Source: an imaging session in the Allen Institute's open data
# Five overlapping groups of inhibitory neurons in the visual cortex of a mouse that brakes for pictures

This mouse had a habit. It ran on a disc while familiar photographs flashed in front of it, and it checked its stride at the flashes, hard for five of the eight pictures and barely for the other three. The same five drew twice as many mistaken licks. Inhibitory neurons in its primary visual cortex told the pictures apart well, yet the size of their summed flash response did not follow this preference.

What organised these neurons was something else. They fell into about five overlapping groups, arranged partly by depth. One shallow group built up its activity between pictures, but only while the mouse ran. Another responded modestly to repeated pictures and strongly to a change or a film. A small, deeper group gave the largest responses to repeats and gained proportionally least from a change. When the running mouse stopped to drink, nearly nine in ten cells fell together.

## The circuit and the session

From other work, inhibitory neurons make up roughly a fifth of the neurons in cortex and come in several families. Parvalbumin (PV) cells quickly inhibit the cell bodies of excitatory neurons. Somatostatin (SST) cells inhibit their dendrites. VIP cells mainly inhibit SST cells and are inhibited by them in return. Neurogliaform cells, common near the surface, supply slow, diffuse inhibition.

In this five-month-old male, the calcium indicator jGCaMP8s was targeted to inhibitory neurons of all families, so every family name attached to a cell below is a guess. The recording followed 455 cell bodies in a column 400 µm wide, at eight depths from 42 to 328 µm, about 11 times a second. That spans roughly layer 1 to the bottom of layer 2/3.

The mouse was at the last stage of training in change detection. A picture appeared for 250 ms, followed by 500 ms of grey, and repeated until another replaced it. A lick within 750 ms of the change earned water. A premature lick restarted the wait, which happened on 78% of trials. The hour held 4,797 flashes and 182 changes, and no flash was left out. Five minutes of grey came before and after, and then a 30-second film played ten times. The mouse caught 70% of changes in the first 37 minutes. In the late task it alternated between sprints and rests and caught 28%.

Activity is given as a percentage of each cell's average fluorescence during the task, after subtracting the glow of the surrounding fibres, the neuropil. A flash response is the rise 100–350 ms after the picture appears.

## A preference that the summed response does not share

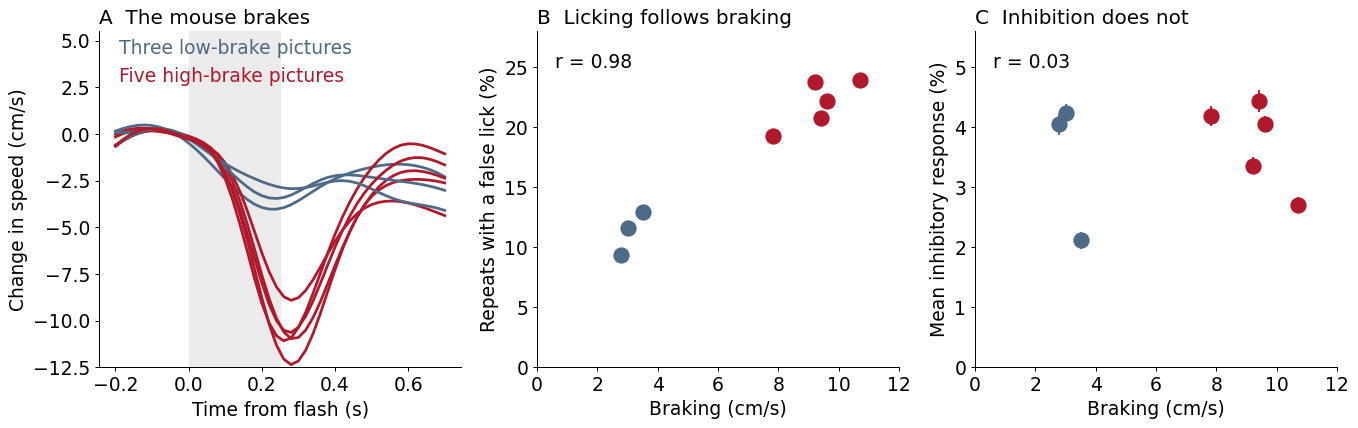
In the first 37 minutes, repeats of five pictures slowed the running mouse by 9.4 cm/s from about 27 cm/s, even when no lick followed. The other three slowed it by 3.1 cm/s. The split held in every part of the session, though braking weakened late. The five pictures drew false licks on 22% of repeats, against 11%, and across pictures braking and false licking were almost perfectly correlated (r = 0.98). Over the whole hour the mouse caught 62% of changes to the five and 32% of changes to the three. The brake looks like the first step of a response that is usually abandoned.

The inhibitory population responded by 3.7% to the five and 3.5% to the three. Its response varied twofold between pictures, but not with braking (r = 0.03). The cells did carry the picture's identity. Their pattern on a single held-out flash named it 77% of the time, where chance is 12.5%. This rose to 86% when the mouse ran at a steady speed and fell to 54% at rest. The pattern also named the new picture on 86% of missed changes, against 94% of caught ones.

Two hints point the other way. The deep group called speed cells below rose about 25 ms sooner for the high-brake pictures, and its earliest response loosely followed braking (r = 0.65). The population's sustained level, on which the flash responses ride, was also about 2.5% lower while those pictures repeated. Eight pictures are too few to establish either link. My guess is that the preference arises where visual signals are turned into action, or in a part of the visual field that this column does not see.

## One shared fluctuation, five groups

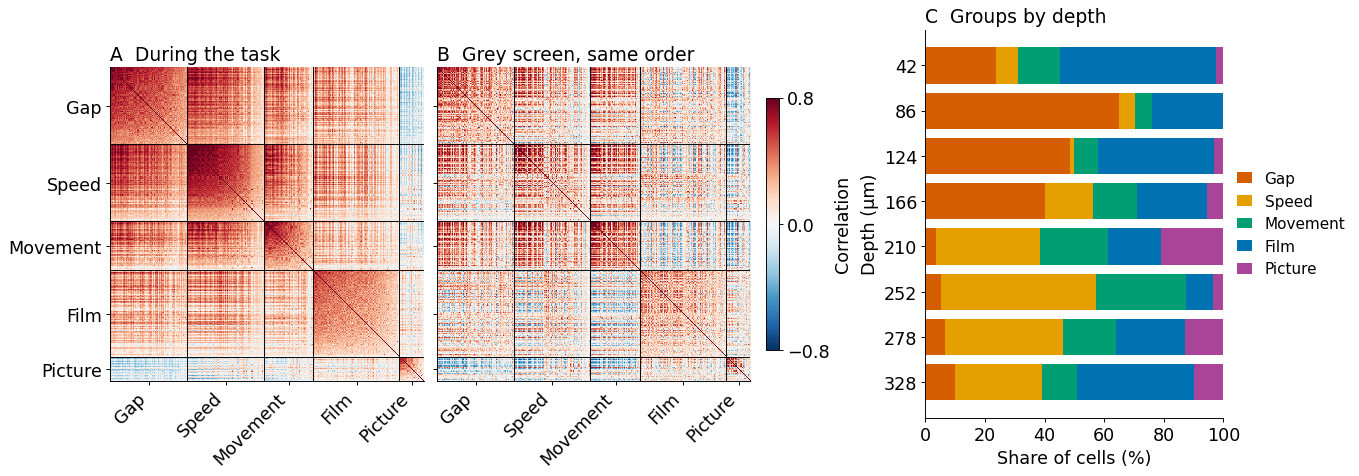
From flash to flash, the cells rose and fell largely together. With slow drift and each picture's average response set aside, one common fluctuation accounted for 32% of the variance, and 94% of cells followed it in the same direction. Running, licking and reward predicted up to two thirds of it. Sideways distance hardly mattered: cells within 75 µm correlated at 0.26, and cells more than 300 µm apart at 0.24.

Within this common motion, the cells could be sorted into five groups by whom they fluctuated with. I name them for what they turned out to do.

The 112 **gap cells** grew active between pictures. They made up 46% of cells at 166 µm and above, and 6% below. The 111 **speed cells** tracked running speed and had the opposite distribution, 8% above and 39% below. The 72 **movement cells**, also mostly deep, responded to even slow movement. The 125 **film cells** occurred at every depth and made up half of the shallowest plane. The 35 **picture cells**, nearly all at 166 µm or deeper, gave the largest responses to repeated pictures.

In the task, which defined the groups, pairs within a group correlated at 0.41 and pairs from different groups at 0.22. A difference remained with behaviour and brain movement accounted for (0.24 against 0.12), and between cells in different planes. It also appeared on the later grey screen, which played no part in defining the groups (0.24 against 0.09). Gap cells and picture cells were the least alike, at −0.14 in the task and −0.10 on grey. Picture cells are dim, however, and these correlations are negative only after the neuropil is subtracted.

The borders are soft. Alternating five-minute stretches put 89% of cells in the same group, but the two halves of the task, with their different behaviour, agreed on only 56%, where chance is 25%. Five is a useful summary of something partly continuous, and four or six groups fit about as well. Other work shows that inhibitory cells of the same molecular type fluctuate together (Bugeon and colleagues, Nature, 2022), so cell type is the probable basis, acting through shared inputs and receptors.

## Gap cells peak early in each flash, the others late

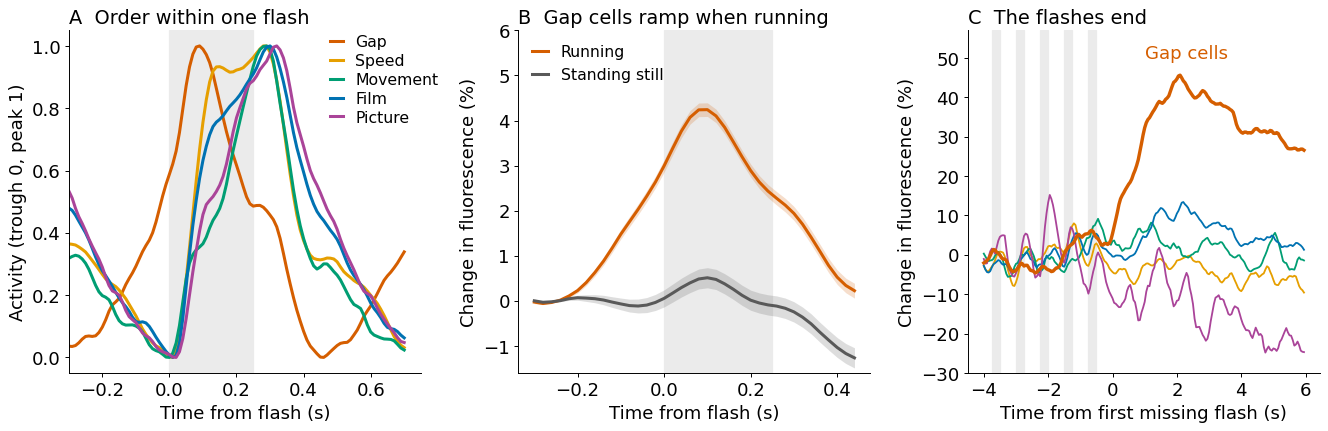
Repeated pictures raised activity in 362 cells (80%) and lowered it in 37 (8%). Among 310 well-driven cells, the median response was half complete at 89 ms, and the middle 80% of cells ranged from 47 to 185 ms. Each cell kept its place in this order across separate sets of flashes (rank correlation 0.89), though less well between running and rest (0.5). There was no steady progression with depth.

Gap cells were already rising when the picture came. They peaked at 90 ms and then fell while it was still on the screen. The other four groups began to rise together and all peaked near 300 ms, but climbed at different rates. Speed cells reached half their response at 75 ms, film cells at 82 ms, picture cells at 125 ms and movement cells at 159 ms. Cells within a group differed more than the groups did, and before the fast neuropil signal is subtracted the four lie within about 15 ms of one another.

The early responses are visual, since they preceded the brake, which was half complete at about 160 ms. Movement cells probably owe much of their late rise to the brake itself, and they rose more than 50 ms sooner for the low-brake pictures. For a given picture, harder braking went with a larger response in movement cells (r = 0.24) and a smaller one in speed cells (r = −0.31). Braking also jolted the brain, but 315 cells still responded on flashes with no change of speed.

At rest the order disappeared. Picture cells came earlier (81 ms) and speed cells later (about 100 ms), and movement cells were as quick as any. Prompt speed cells and slower picture cells would fit the known contrast between PV cells, which respond promptly to excitation, and SST cells, whose inputs build up with repeated spikes. But a lag that vanishes at rest more probably reflects inputs that change with running than a fixed property of the cells.

## Gap cells ramp only when the mouse runs

In all, 141 cells (31%) climbed during the last 300 ms of grey before a flash, including 71% of gap cells. The neuropil around them dimmed over the same interval, so subtracting it enlarges the ramp, but most gap cells ramped without that subtraction.

In the late task, with the same pictures on the screen, gap cells ramped by 2.1% when the mouse ran and by −0.2% when it stood still. The ramp was not an echo of speeding up after each brake, because it was as large when the running mouse did not accelerate. Nor did it need good performance: during running it was about the same early and late in the hour.

When the task ended, the mouse met its first missing flash of the day. It kept running at about 45 cm/s, and gap cells surged by 39% over the next one to four seconds. No comparable moment of fast running during the task produced more than 26%. This happened only once, but across the population the cells with steeper ramps surged more (rank correlation 0.58). Gap cells then stayed high through five minutes of grey. A resting mouse facing grey had gap cells as bright as a running mouse facing flashes late in the task.

VIP cells are known to ramp between familiar pictures in this task, and to ramp further when one is left out (Garrett and colleagues, eLife, 2020). That and their shallow position make VIP the likely identity of many gap cells. The ramp looks like anticipation, but a simpler mechanism would do. Running or arousal supplies a steady drive, each picture recruits inhibition that knocks the cells down, and they recover in the gap. Without the drive there is little to recover towards. Picture cells, which rise as gap cells fall, are a candidate source of that inhibition, although correlations cannot show a connection.

## Running lifts most cells, depending on what is on the screen

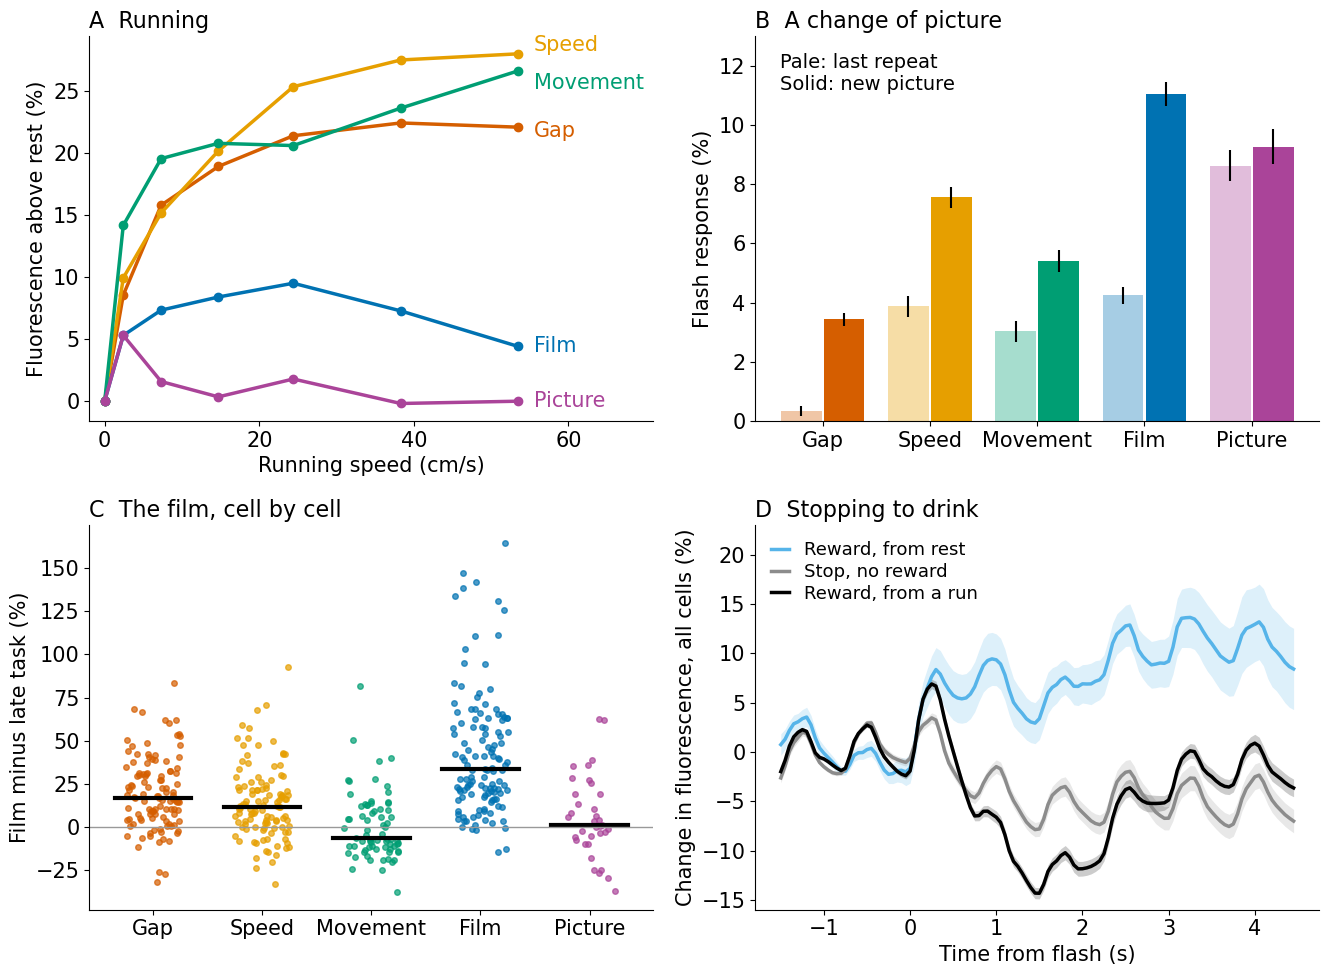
In the late task, running raised 388 cells (85%) and lowered 17 (4%). The median cell brightened by 19%, several times the response to a flash. Gap, speed and movement cells gained 24–30%, film cells 7% and picture cells 3%. Movement cells had made half their gain by a shuffle of 1–5 cm/s. Speed cells had made about a third of theirs by then and kept climbing to about 40 cm/s.

Running also enlarged the flash response, from 1.6% to 4.5% in speed cells and from 2.1% to 3.9% in film cells. Picture cells had no such boost, and their response went from 12.0% to 8.5%.

On the grey screen the population divided. Running raised 243 cells and lowered 88, of which 72 were film or picture cells. These decreases need caution. The neuropil brightens with running, and before it is subtracted both groups are flat on grey, as is the picture cells' flash response between rest and running. The firm result is that these two groups brighten much less with running than their neighbours do.

Other work found that on a grey screen running tends to suppress PV cells above 300 µm and excite deeper ones, and that visual input changes how running acts on the circuit (Dipoppa and colleagues, Neuron, 2018). The groups here do not map neatly onto that division. Most speed cells lay above 300 µm, and film cells were common in layer 1, which has almost no PV cells, so they probably mix several families. A plausible mechanism is that running brings both direct modulatory drive and more inhibition from neighbours, and that visual excitation tips the balance between them.

## Film cells answer change, and picture cells answer repeats

A change of picture more than doubled the population's flash response, from 3.3% to 7.3%. It enlarged the response of 264 cells (58%) and reduced that of 8. Film cells gained most, from 4.2% to 11.1%. Even gap cells responded, going from 0.3% to 3.4%. Picture cells gained least, from 8.6% to 9.3%, although before the neuropil is subtracted they go from 5.6% to 8.6%. They were nevertheless the best guide to which picture was showing. The 35 of them named it 43% of the time, against 25–34% for equal numbers from other groups.

The change signal was not a by-product of stopping. Changes and repeats that provoked equally hard braking gave 7.8% and 3.3%, and the response tripled on 25 changes during which the mouse stood still. It said little about the outcome. Caught changes gave 7.7% and missed ones 6.8%, a difference that was not reliable once speed, picture and time were allowed for. Many misses were really slow responses: 18 of the 29 in the first 37 minutes were followed by a lick within a second.

The film separated the groups further. With running and rest weighted equally, the median film cell was 33% brighter than in the late task, and the median picture cell 1% brighter. Of the 65 cells that gained more than 50%, 43 were film cells. The group stayed high through all ten showings, including two during which the mouse hardly moved. Cells with a larger change signal tended to gain more from the film (rank correlation 0.34).

Film cells therefore have a large range that repeated, familiar pictures leave unused. They probably pool excitatory neurons that adapt to repetition and recover when the input changes. The film also differs from the flashes in motion, contrast and continuity, so its effect need not reflect novelty. Picture cells, which are deeper, selective and least like gap cells, resemble a subset of SST cells.

## Most cells quieten when the mouse stops to drink

On 70 rewarded trials that began with the mouse running, the change response gave way to a trough. The population lay 12% below its earlier level at 1.1–1.9 s and began to recover as licking ended, at about 2 s. Activity fell in 401 cells (88%) and rose in 9. It fell at every depth, and in 111 of the 112 gap cells, while picture cells as a group barely moved.

Stopping explains part of this. The cells most lifted by running fell furthest, and 80 unrewarded stops produced a similar pattern across cells. Those stops lowered the population by only 5%, however, even though they began from faster running. On 15 rewards collected from rest the population rose by 5%, but it had started about 16% lower. From a run or from rest, it therefore reached much the same low level during drinking, a little above that of a quietly resting mouse.

The fall in gap cells is unexpected if they are VIP cells. Reward activates most VIP cells across the cortex, including visual cortex, during early learning of an auditory task (Szadai and colleagues, eLife, 2022). Here the reward was well practised and usually interrupted a run. My guess is that turning from the screen to the spout withdraws the arousing drive more completely than a pause does, and that this outweighs any reward signal. Eyelid or brain movement during licking could contribute. A shift of focus alone should have brightened more of the cells.

## What this column suggests

In this mouse, the level of inhibitory activity was set mainly by the animal's state and by the kind of visual input, while the pattern across cells carried the picture. An average over all inhibitory neurons would have hidden groups that peak about 200 ms apart in the flash cycle and differ severalfold in their response to running and change.

These are observations from one column on one day, so they cannot show what learning created. No pupil measurement was available and rests came mostly late, so running stands for arousal and engagement as well as locomotion. Speed, movement and picture cells brightened by 15–20% over the hour, which may include a drift of focus. The sharp step in group membership between 166 and 210 µm coincides with the division between the microscope's upper and lower sets of planes, so its abruptness needs confirming. The clearest prediction is molecular: gap cells should prove rich in VIP cells and, more tentatively, picture cells in SST cells and speed cells in PV cells.

